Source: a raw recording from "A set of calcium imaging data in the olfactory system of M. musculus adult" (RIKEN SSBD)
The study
In vivo two-photon calcium imaging at several levels of the adult mouse olfactory system, comparing activity during nasal airflow (natural breathing, artificial sniffing or continuous flow) and during odors at several dilutions.

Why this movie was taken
It is one trial of a concentration series with butyric acid and 'Hex' (hexanoic acid or hexanal); here butyric acid 1:8100, read from the file label. The mouse is alive and tracheotomized, with artificial sniffing about every 0.6 s (inferred). GCaMP3 (brighter when calcium rises) is in mitral/tufted cells, probably their dendrites in glomeruli (inferred). Both panels show the same 497 x 24 µm strip, 0.66 µm per pixel, enlarged 3x. Top: gray fluorescence, fixed contrast, lightly smoothed. Bottom: dF/F against the mean of 48-53 s, blurred: black no change, red +30%, yellow +80%, white +150% or more, blue -25%, cyan -50%. The 208 frames are 0.106 s apart, each the mean of 3 scans, covering 48.0-69.8 s of a 73 s recording. Stimulus times are not recorded; odor onset near 55 s is inferred from other trials. There is no motion or bleaching correction, so tissue shifts can also change dF/F.

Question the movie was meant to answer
Does fluorescence in this strip change around the odor presentation at this dilution, and if so where, when and in which direction?

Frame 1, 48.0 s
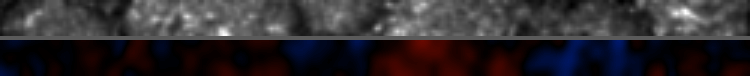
The strip probably crosses a row of glomeruli in the olfactory bulb, where mitral and tufted cells spread their apical dendritic tufts. In the mouse, each glomerulus collects axons from sensory neurons that express one odorant receptor. Those axons release glutamate onto the tufts, while periglomerular and short-axon cells shape the response by inhibition. Depolarization and spikes bring calcium into the dendrites, and GCaMP3 brightens, following it with a lag of tenths of a second. Here the tufts appear as mottled fluorescent domains, roughly 50 to 110 µm wide, separated by darker gaps that are probably glomerular borders or vessels.

The trial asks which of these domains weak butyric acid excites or suppresses on top of the drive from artificial sniffing. Airflow alone can activate some sensory neurons, which are mechanosensitive as well as odor-sensitive.

The network is now in its pre-odor state, several seconds before the inferred onset. Most tufts sit near their baseline mean, but one domain just past the middle is modestly above it and its dimmer neighbour is slightly below. Because the changes follow domain outlines, they may reflect sniff-coupled or spontaneous activity that differs between glomeruli, although noise or tissue movement could also contribute in a single frame.

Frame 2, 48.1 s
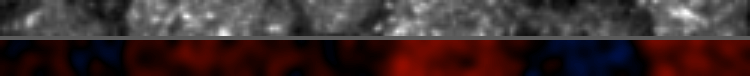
Several glomeruli brighten together within about 0.1 s, as expected if one sniff drives many mitral/tufted tufts at once, but this is one step and not yet an event. The domain just past the middle goes further above its baseline (about +11%), the domain at the far end moves from near baseline to about +9%, and the broad domain nearer the other end rises slightly (about +6%). The dim domain between the two strongest stays partly below its mean, so the rise is not uniform along the strip.

If this is calcium, airflow-sensitive sensory axons are probably releasing glutamate onto these tufts, while the dim one receives less drive or more inhibition. A repeat every 0.6 s or so would support that. The tissue moves sideways by less than about half a micrometre between the frames, so lateral movement is unlikely to cause the rise, although a change of focal depth could add to it. Odor is an unlikely cause, about 7 s before its inferred onset.

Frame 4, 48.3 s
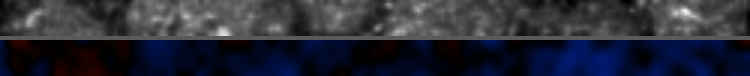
The brief, shared rise subsides within about 0.2 s. The domain just past the middle and the one at the far end fall in two steps, from modestly above their mean to near or slightly below it, while the broad domain falls from slightly above to slightly below. The dim neighbour sinks further below its mean, and only the domain at the near end stays close to baseline or slightly above.

If this is calcium, the tufts are probably between sniffs: sensory axons release less glutamate, and pumps and exchangers clear calcium from the dendrites. The baseline averages over sniff peaks, so a dip below it can be a trough and need not mean active inhibition. However, GCaMP3 usually decays over several tenths of a second, so a fall this quick and widespread may also include a small focus shift or noise. A rebound at the sniff interval would favour airflow-driven activity, although sniff-locked movement could repeat too.

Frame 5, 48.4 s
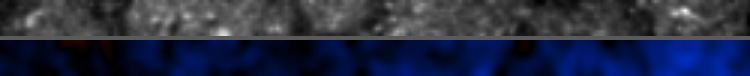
The mitral/tufted tufts sink further into the shared trough, and its deepest point moves. The far-end domain falls most, from about 5% to about 14% below its mean. The domain just past the middle goes from near baseline to about 7% below, and the near-end domain loses its small elevation. The dim neighbour, lowest 0.1 s ago, stays low at about -8% but barely deepens, so the domains do not fall in step.

If this is calcium, the tufts are probably still between sniffs, with little glutamate arriving and calcium being cleared. The decline now spans about 0.3 s, which fits GCaMP3 decay better than a one-frame drop would. Different timing could reflect each glomerulus's own sensory input and local inhibition. However, a small patch in the dark gap beside the dim domain turns slightly positive as its surroundings fall, which is more like noise than dendritic signalling. No rebound has appeared yet, so sniff coupling remains untested.

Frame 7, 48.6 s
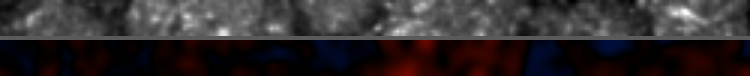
The mitral/tufted tufts rebound together, which is the repeat the sniff explanation needed. The trough barely eases at 48.5 s, when the far end is still about 11% down and the dim neighbour about 7%. Within the next 0.1 s most domains cross to baseline or slightly above. The domain just past the middle again rises highest, to about +5%, and the dim neighbour again stays partly below its mean, as does the small domain just before the middle.

This comes about 0.5 s after the 48.1 s rise and may not yet be at its peak, so it fits the inferred sniff interval. If it is calcium, a new airflow pulse is probably releasing glutamate onto many tufts at once, with receptor type and local inhibition setting each glomerulus's share. One repeat does not prove coupling. The far end climbs from about -11% to about +2% in one frame, almost evenly across the domain and without sideways movement. That fits a shared sensory drive better than a displaced process, although a small change of focal depth is not excluded.

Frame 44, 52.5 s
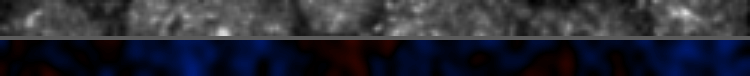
The mitral/tufted tufts remain in a rhythmic pre-odor state, with no lasting gain or loss in any glomerulus. Since 48.6 s their fluorescence has risen and fallen every 0.60 s, which matches the inferred sniff interval and strengthens the case for airflow-driven input. The far-end domain pulses most, roughly from -12% to +12%, followed by the domain past the middle, so their sensory axons probably respond most to airflow. In the latest cycle the far end goes from about -9% to +11% and back to -6% within about 0.4 s. The tissue does not move sideways at this rhythm, so movement is a weak explanation.

The broad domain leads the cycle on average, with the small domain before the middle about 0.07 s and the near-end domain about 0.1 s behind it. Different sensory latencies, local inhibition or mixes of mitral and tufted cells could cause this; in other mice, tufted and mitral cells lock to different sniff phases (PMC7378796).

The dim neighbour now pulses about as much as the broad domain, so weaker drive or stronger inhibition is not a fixed property of it.

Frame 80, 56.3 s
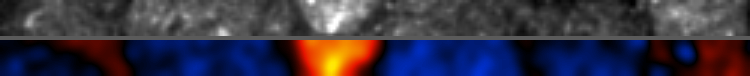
Two glomeruli have been strongly excited, probably by butyric acid, and one is already losing its response. The far-end tufts respond first: after six more pre-odor sniff pulses they jump to about +33% in one frame at 55.1 s and peak near +47% at 55.4 s. The small domain before the middle follows about 0.1-0.2 s later, reaching about +44% on its first pulse and +73% at 55.9 s (about +100% at its core). It eases to about +36% and climbs again by 56.3 s, so sniffs modulate a sustained odor drive. Meanwhile the far end falls smoothly, without sniff pulses, to a patchy +5%. Receptor adaptation, depolarization block of its sensory axons or local inhibition could shorten its response.

Sensory axons with butyric-acid-sensitive receptors are probably releasing glutamate onto these tufts. The rises stop at glomerular borders while landmarks stay in place, so movement cannot explain them.

From 55.0 s the domain past the middle drops to about -12% and its pulses shrink from about 14 to 5 points; the broad domain dims by about 7%, with shrunken pulses. This abrupt start suggests inhibition, perhaps by short-axon and periglomerular cells, rather than bleaching or slow drift.

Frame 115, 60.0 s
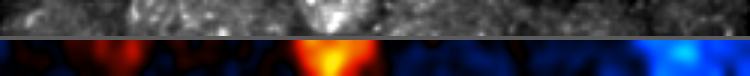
The mitral/tufted network has shifted from early excitation to sharper contrast between glomeruli. The far-end tufts cross below baseline at about 56.4 s, reach about -27% by 57.4 s and then stay flat near -30% (about -45% at their core), with no sniff pulse left. Before odor this glomerulus pulsed most, so it has lost both its tonic and its airflow-driven calcium. Depolarization block or adaptation of its sensory axons, or periglomerular and short-axon inhibition, could do this. Elsewhere, suppressed mitral/tufted calcium nearly always came with suppressed glutamate input (PMC8059884), which favours a loss of sensory drive. Bleaching or defocus is unlikely: the broad domain has recovered to near baseline, and the same silencing follows butyric acid at 1:900 and 1:300, whereas with 'Hex' this glomerulus keeps pulsing.

The small domain still cycles between about +27% and +57%. Its peaks have eased from about +70%, so its drive adapts only partly. The domain past the middle is still about 3-12% low, with weak pulses.

A slow rise of about 10% has built up along the border between the near-end and broad domains. Sideways movement is far too small to cause it, but a depth change could.

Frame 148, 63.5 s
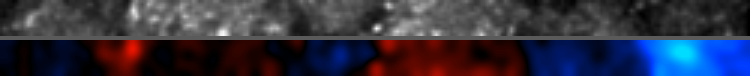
The odor response has ended in the small domain before the middle. Its last strong pulse, about +53%, comes at 60.6 s and a weaker one, about +31%, at 61.3 s. Its tufts then fall to baseline by about 62.0 s and dip to about -8%. Butyric acid was probably withdrawn near 61 s, ending glutamate release from their sensory axons; trials at 1:900 and 1:300 end at nearly the same time, so late adaptation is less likely.

The domain past the middle does the reverse. From about 61.9 s its pulses grow, reaching about +24% by 62.5 s, and they now run from just above baseline to about +24%, larger than before odor. The broad domain also rises. Airflow drive evidently continues, and release from odor-evoked inhibition, perhaps with rebound, could enhance it. The other butyric acid trials show the same rebound, so a chance focus change is unlikely.

The far-end tufts sink further, from about -30% to -36% as the odor ends, without pulsing. If odor is gone, inhibition driven by the small domain becomes a weaker explanation. Lasting sensory silencing, slow odor clearance or persistent local inhibition remain possible.

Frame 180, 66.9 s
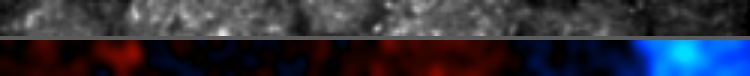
Most of the mitral/tufted network has returned to a sniff-locked state resembling the pre-odor one, but the far-end glomerulus has not. The near-end, broad and small domains again swing weakly around baseline, so the small domain's odor response has not returned. In the domain past the middle, pulse peaks decline gradually from about +27% at 63.7 s to about +15%, and it now reaches baseline between sniffs. This decay over several seconds fits a fading rebound from inhibition.

The far-end tufts stay about 36% down with no pulse, although airflow still drives their neighbours. They sit below even their pre-odor troughs of about -12%, so they have lost tonic as well as sniff-driven activity. Prolonged silencing of their sensory axons, or lasting local inhibition, could do this. Defocus is unlikely, because the other butyric acid trials show the same loss and the 'Hex' trials do not.

The near-end/broad border stays about 10-15% above baseline and pulses weakly at the sniff rate. A slow calcium signal in dendrites or juxtaglomerular cells there could explain it, although a change of focal depth is not excluded.

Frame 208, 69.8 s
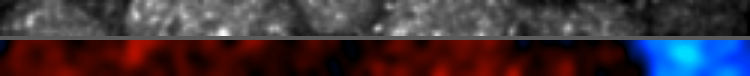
The mitral/tufted network ends the trial in its sniff-locked state, with the far-end glomerulus still silent. In the last cycle most domains fall from a shared peak to a trough within about 0.3 s, then peak again about 0.6 s after the first. The weak elevation now is the end of that pulse, which is the largest of the trial in the near-end domain (about +11%), and it is not a slow gain since 66.9 s.

The broad domain again leads the near-end one by about 0.1 s, the same order as before odor. This supports glomerulus-specific latencies from sensory input or local inhibition. The small domain shows only ordinary sniff pulses, up to about +10%, with no odor response left. The domain past the middle still peaks near +15%.

The far-end tufts stay about 36% down without a pulse, more than 12 s after they first reached about -27%. A lasting loss of sensory drive or persistent inhibition could explain it.

Overall, dilute butyric acid probably excited the small domain for about 6 s and the far end for about 1.3 s, before the far end's prolonged silence. The near-end/broad border fades to about +2% between sniffs near 68.8 s, then pulses again with its neighbours.

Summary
Each glomerulus pools axons from sensory neurons that share one odorant receptor. The axons excite mitral/tufted tufts, and local interneurons shape that input. GCaMP3 reports the resulting calcium.

From 48 to 55 s, every domain rose and fell at 0.60 s, as expected if each artificial sniff drives them. The far-end domain pulsed most (about 22 points), and the broad domain led the near-end one by about 0.1 s. Landmarks did not move sideways at this rhythm.

At about 55.1 s the far-end tufts jumped, peaking near +47% at 55.4 s. The small domain before the middle followed 0.1-0.2 s later, peaking near +73% (about +100% at its core). It then pulsed at the sniff interval on a raised floor, its peaks easing to about +55%, until about 61.5 s; a dip of a few percent followed. The far end crossed below baseline at about 56.4 s, lost its pulses, and stayed near -30%, then -36%, through 69.8 s. The domain past the middle fell about 10-12% with smaller pulses during the odor, then rebounded to pulses of up to +27% that faded over several seconds.

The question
Yes, fluorescence changes around the inferred odor time, in different directions. The small domain increases from about 55.2 to 61.5 s. The far end increases for about 1.3 s, then decreases without recovering by 69.8 s. The domain past the middle decreases during the odor and increases after it; the broad domain does so more weakly. These changes follow glomerular borders, and sideways drift stays below about half a micrometre. Trials with butyric acid at 1:900 and 1:300 repeat the small-domain, far-end and past-middle responses, whereas in 'Hex' trials the small domain is not excited during the odor and the far end keeps pulsing. This makes butyric acid the likely cause, although no stimulus time or blank is available. The two main responses are nearly the same size at all three dilutions, so both glomeruli may be saturated even here.

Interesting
1. The far-end glomerulus, the most strongly sniff-driven before odor, is excited briefly and then loses both baseline fluorescence and pulsing for more than 12 s. It does the same in the other two butyric acid trials and starts each trial pulsing again, so local defocus or bleaching is unlikely. Depolarization block or adaptation of a very sensitive receptor's axons, or lasting inhibition, could cause it. I am confident of the silencing but not its cause. Imaging the sensory axons or glutamate, using much lower dilutions, and blocking GABA receptors would separate these.

2. The small domain pulses weakly before odor but strongly during it, at the sniff interval. Each sniff probably delivers a fresh odor pulse onto a sustained drive. I am fairly confident. Recording airflow, changing the sniff rate and using continuous flow would test this.

3. The domain past the middle is suppressed while the odor lasts and pulses more strongly than before once it ends. Inhibition from butyric-acid-driven glomeruli, then release or rebound, could explain this. It repeats in all three butyric acid trials, but direct suppression of its own sensory input is not excluded. Silencing short-axon or periglomerular cells, or imaging the sensory axons, would test it.

